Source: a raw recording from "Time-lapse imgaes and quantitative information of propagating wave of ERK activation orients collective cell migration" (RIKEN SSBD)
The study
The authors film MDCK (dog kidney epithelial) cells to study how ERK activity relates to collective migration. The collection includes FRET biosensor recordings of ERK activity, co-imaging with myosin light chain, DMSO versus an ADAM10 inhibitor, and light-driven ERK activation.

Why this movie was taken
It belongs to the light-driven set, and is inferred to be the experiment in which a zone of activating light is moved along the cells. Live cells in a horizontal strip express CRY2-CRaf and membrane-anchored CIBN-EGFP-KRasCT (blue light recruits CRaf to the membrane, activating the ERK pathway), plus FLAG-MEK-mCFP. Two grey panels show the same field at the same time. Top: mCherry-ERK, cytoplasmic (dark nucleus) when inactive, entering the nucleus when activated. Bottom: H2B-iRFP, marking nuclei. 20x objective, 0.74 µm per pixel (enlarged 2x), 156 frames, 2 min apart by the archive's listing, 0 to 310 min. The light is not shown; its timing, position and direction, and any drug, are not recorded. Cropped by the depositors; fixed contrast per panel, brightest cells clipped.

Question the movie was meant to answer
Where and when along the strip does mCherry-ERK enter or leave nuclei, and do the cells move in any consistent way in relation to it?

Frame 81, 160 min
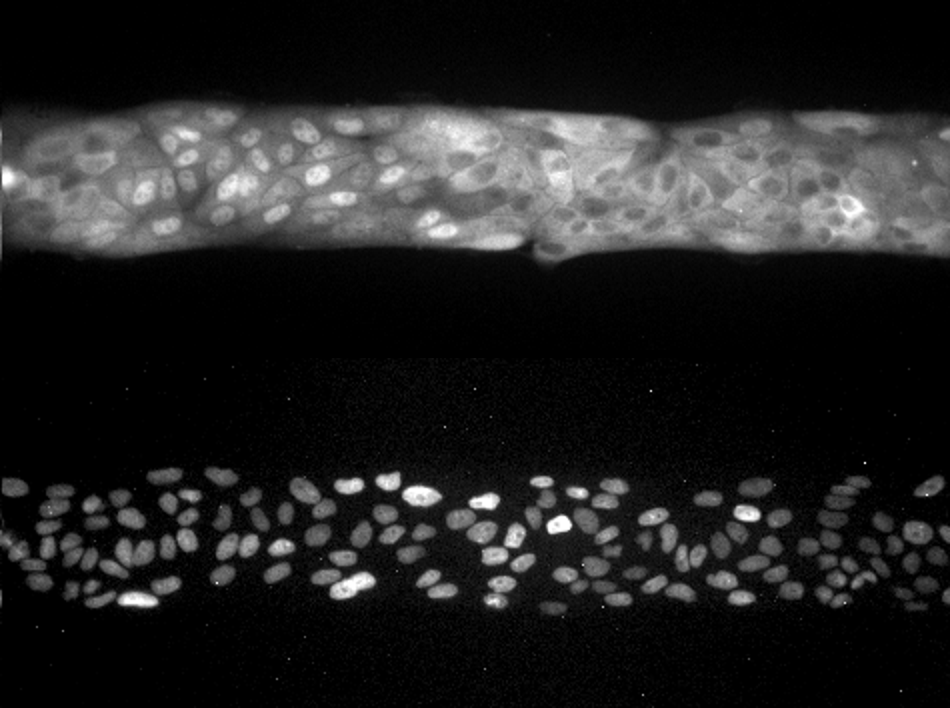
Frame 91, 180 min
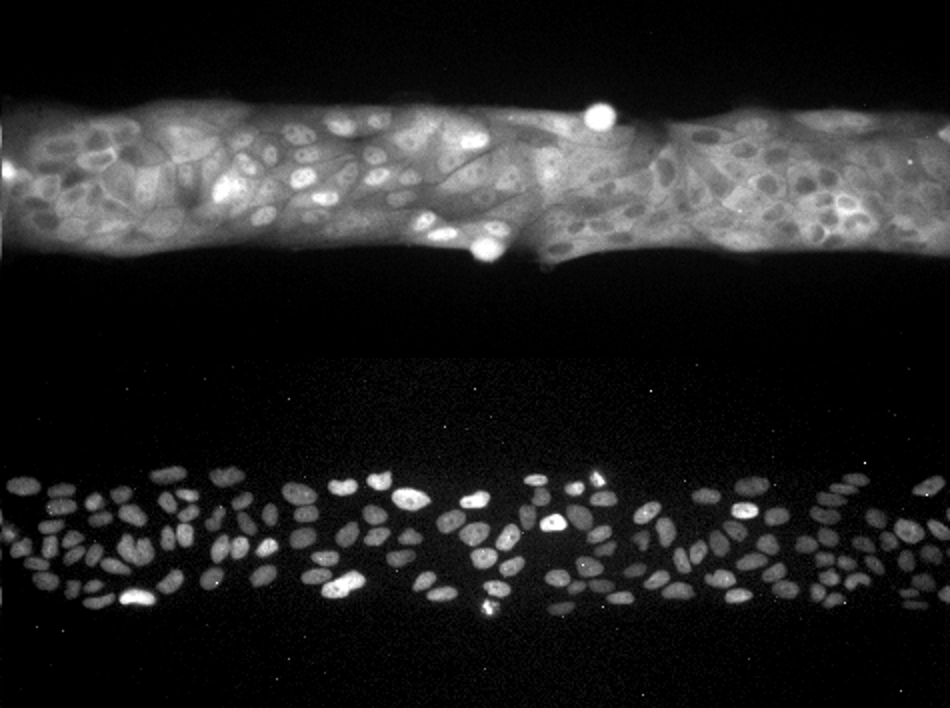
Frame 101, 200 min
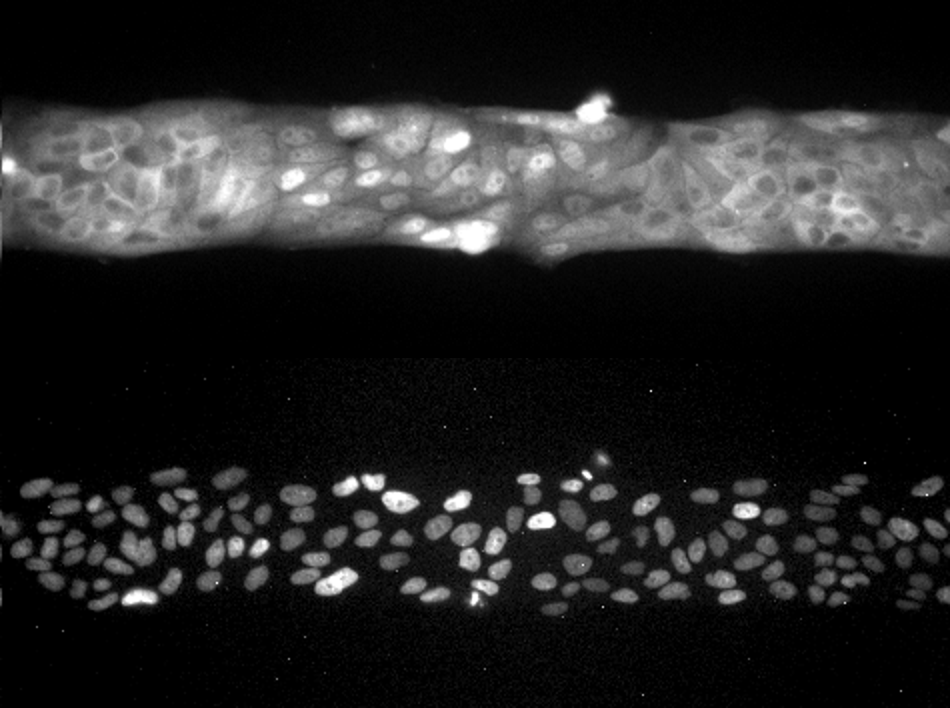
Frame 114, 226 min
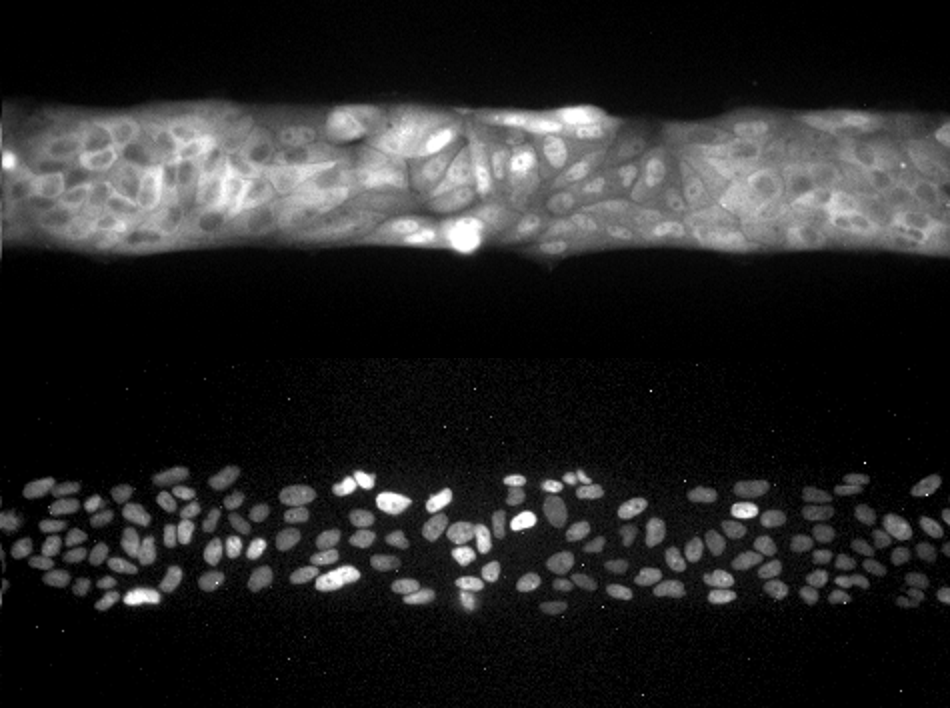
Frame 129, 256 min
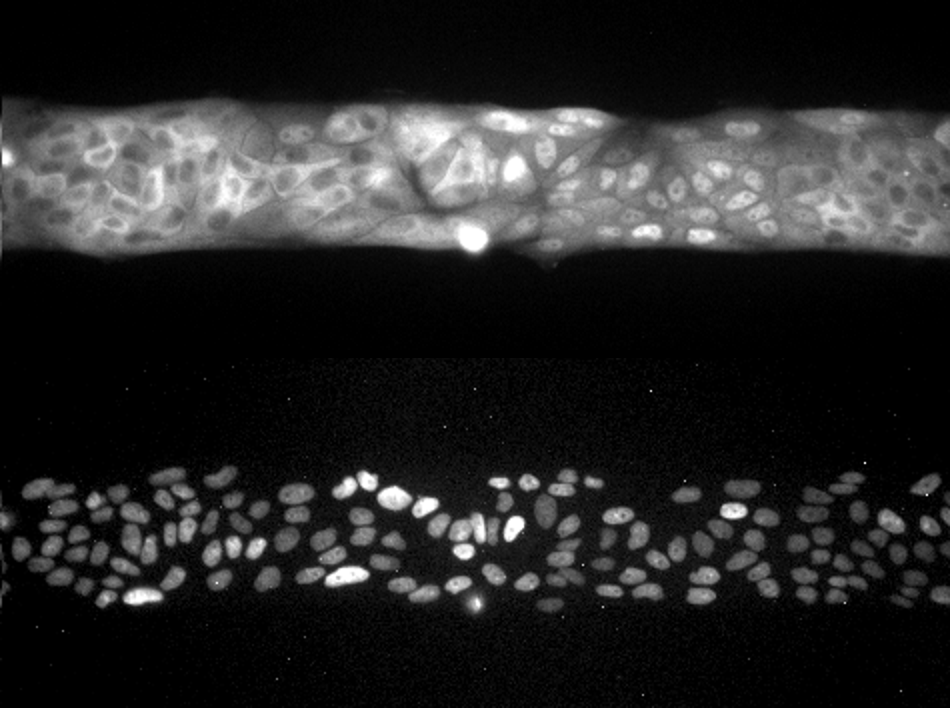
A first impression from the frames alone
Cells slow before ERK falls, as if motion follows the ERK gradient or time since activation rather than ERK level. Seen: nuclei move fastest against the band in its leading half and almost stop near its rear border, although cells stay ERK-active for about 70–85 min. Inference: the drive may adapt, may depend on the ERK slope or neighbour tension at the front, or may be cancelled by crowding at the rear. These give different models of how a wave steers cells; a simple rule that active cells move does not fit.

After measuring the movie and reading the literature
Cells slow before their ERK signal drops
As a presumed light-driven band of ERK activity swept along one strip of kidney cells, 27 of 30 measured cells lost half of their peak speed before their own ERK reporter had half fallen, typically by about 18 minutes.

What could not be tested comes first. One movie, one band speed and one band width cannot identify a cause. Slowing ahead of ERK was not shown in either of the two other movies and is weak in this movie's own initial block.

A block of cells switches ERK on almost together at about 122-130 min. The active zone then travels right at 155 um/h, front and rear alike, which fits a moving light pattern that is itself not recorded. Cells move left, against it.

In the travelling zone the observation holds. Speed peaks 16-20 min after a cell's ERK switches on and then declines while nuclear ERK sits on a plateau. In 27 of 30 cells speed has halved before the reporter has half fallen, by a median of 18 min. If speed simply followed each cell's own reporter with real noise added, the same code would give 10 of 30 and no gap. The ensemble curves give 28 min.

Could processing produce it? The gap is measured per cell, so averaging does not create it, and raw displacements agree. Drift, repeated frames and clipping do not explain it. The movie is an 8-bit, cropped, fixed-contrast export. Contrast scaling cannot move nuclei, but reporter saturation could hide an earlier fall in kinase activity, and that is not excluded.

The interpretation is only partly right. ERK level is the best simple instantaneous predictor of speed (R2 0.58); the instantaneous gradient is poor (about 0.1). Delayed-gradient and adaptation models fit the travelling zone but fail in the block. There, cells activated together moved differently by position: 24.5 um/h on the right (n=7) and 9.6 on the left (n=4) at 20-30 min. Seven right-hand cells were still at full speed at 40-50 min, so a fixed clock in each cell is not enough. Only 2 of 9 right-block cells slowed by more than 5 um/h in the last quarter, which goes against a general rule of early slowing. Crowding is unlikely. A simplified swelling-and-friction model fits only in part.

My reading, an inference at about 45%, is a delayed response to the leading edge of an ERK domain, shared between neighbours and opposed near its rear border.

The source appears to be Aoki 2017, which I could not open; secondary sources confirm migration driven by scanned light against the wave. The nearest paper opened is the Asakura 2021 model. What remains as new is the measured per-cell timing. A useful test is to vary band width and speed, add a stationary band, and use a faster ERK reporter.

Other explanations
1. Instantaneous ERK gradient: came out against. R2 0.08-0.12 versus 0.58 for ERK level. A delayed, smoothed gradient reaches 0.53-0.67 in the travelling zone but about 0 in the block. The delayed form overlaps with the best explanation.
2. Cell-autonomous adaptation (time since activation): best travelling-zone fit (R2 0.83) but -3.2 on the block; right-block cells (n=7) are still at -24.7 um/h at 40-50 min while left cells hardly moved. For: the +18-27 min peak recurs in both other movies. About 20% as main cause.
3. ERK level alone: best simple instantaneous predictor (0.58), so 'rather than ERK level' overstates. Rejected as a full account in the travelling zone by the surrogate (27 versus 10 of 30), but right-block cells are compatible with it (2 of 9 slow). About 10%.
4. Crowding at the rear: density relative to pre-light is 1.01 at peak speed, 1.03 at -140 to -180 um and 1.07 behind, against 1.05-1.10 ahead. A small rise does accompany slowing, and adding density raises R2 only from 0.58 to 0.60. About 5%.
5. Published swelling and friction mechanics: in my simplified 1D version R2 was 0.51 at best, with the peak too far back and the block mispredicted. This is not an exact test of the authors' model.
6. Reporter saturation or slow nuclear export: kinase activity could already be falling under a flat plateau. Untested here and not excluded; about 20%.

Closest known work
Nearest opened: PMC7892579 (Asakura 2021), a model in which ERK raises cell size and mobility and an imposed travelling ERK wave drives flow against itself. Same: direction, imposed wave, velocity field shown. Different: simulated Gaussian waves; I saw no measured timing of cell speed against ERK decline in the parts read. What is left as new is only that measured timing, per cell, under a broad imposed band.
PMC9573968 (review, passages read): scanned-light migration in Aoki 2017; in Hino 2020 stretch precedes and contraction follows the ERK wave. No speed-versus-reporter timing.
PMC12377714 (passages read): natural wave full width at half maximum 30 min; ERK waves direct polarity. No broad imposed band.
PMC7935486 (passages read): cochlear ERK waves opposite to flow, with cross-correlation. Different tissue, spontaneous waves.
PMC6387119 (passages read): summary of light-driven waves inducing migration.
Aoki 2017, Hino 2020 and Boocock 2021 were not available.

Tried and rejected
- Regressions on level, gradient, rise rate, density, lags and memory; none transferred from the travelling zone to the block.
- Swelling/friction chain, 5486 random parameter sets.
- 'Last quarter slower' sign count, because the pre-light null gives 0.74-0.78; replaced by the own-reporter surrogate.
- Treating cells as independent: the Wilcoxon p=5e-6 is optimistic; the cluster bootstrap is used instead.
- Replication in long spontaneous pulses: slowing present, but ERK falls as well.
- Drift, duplicated frames and clipping as causes.
- One script failed on a syntax error and was rerun.

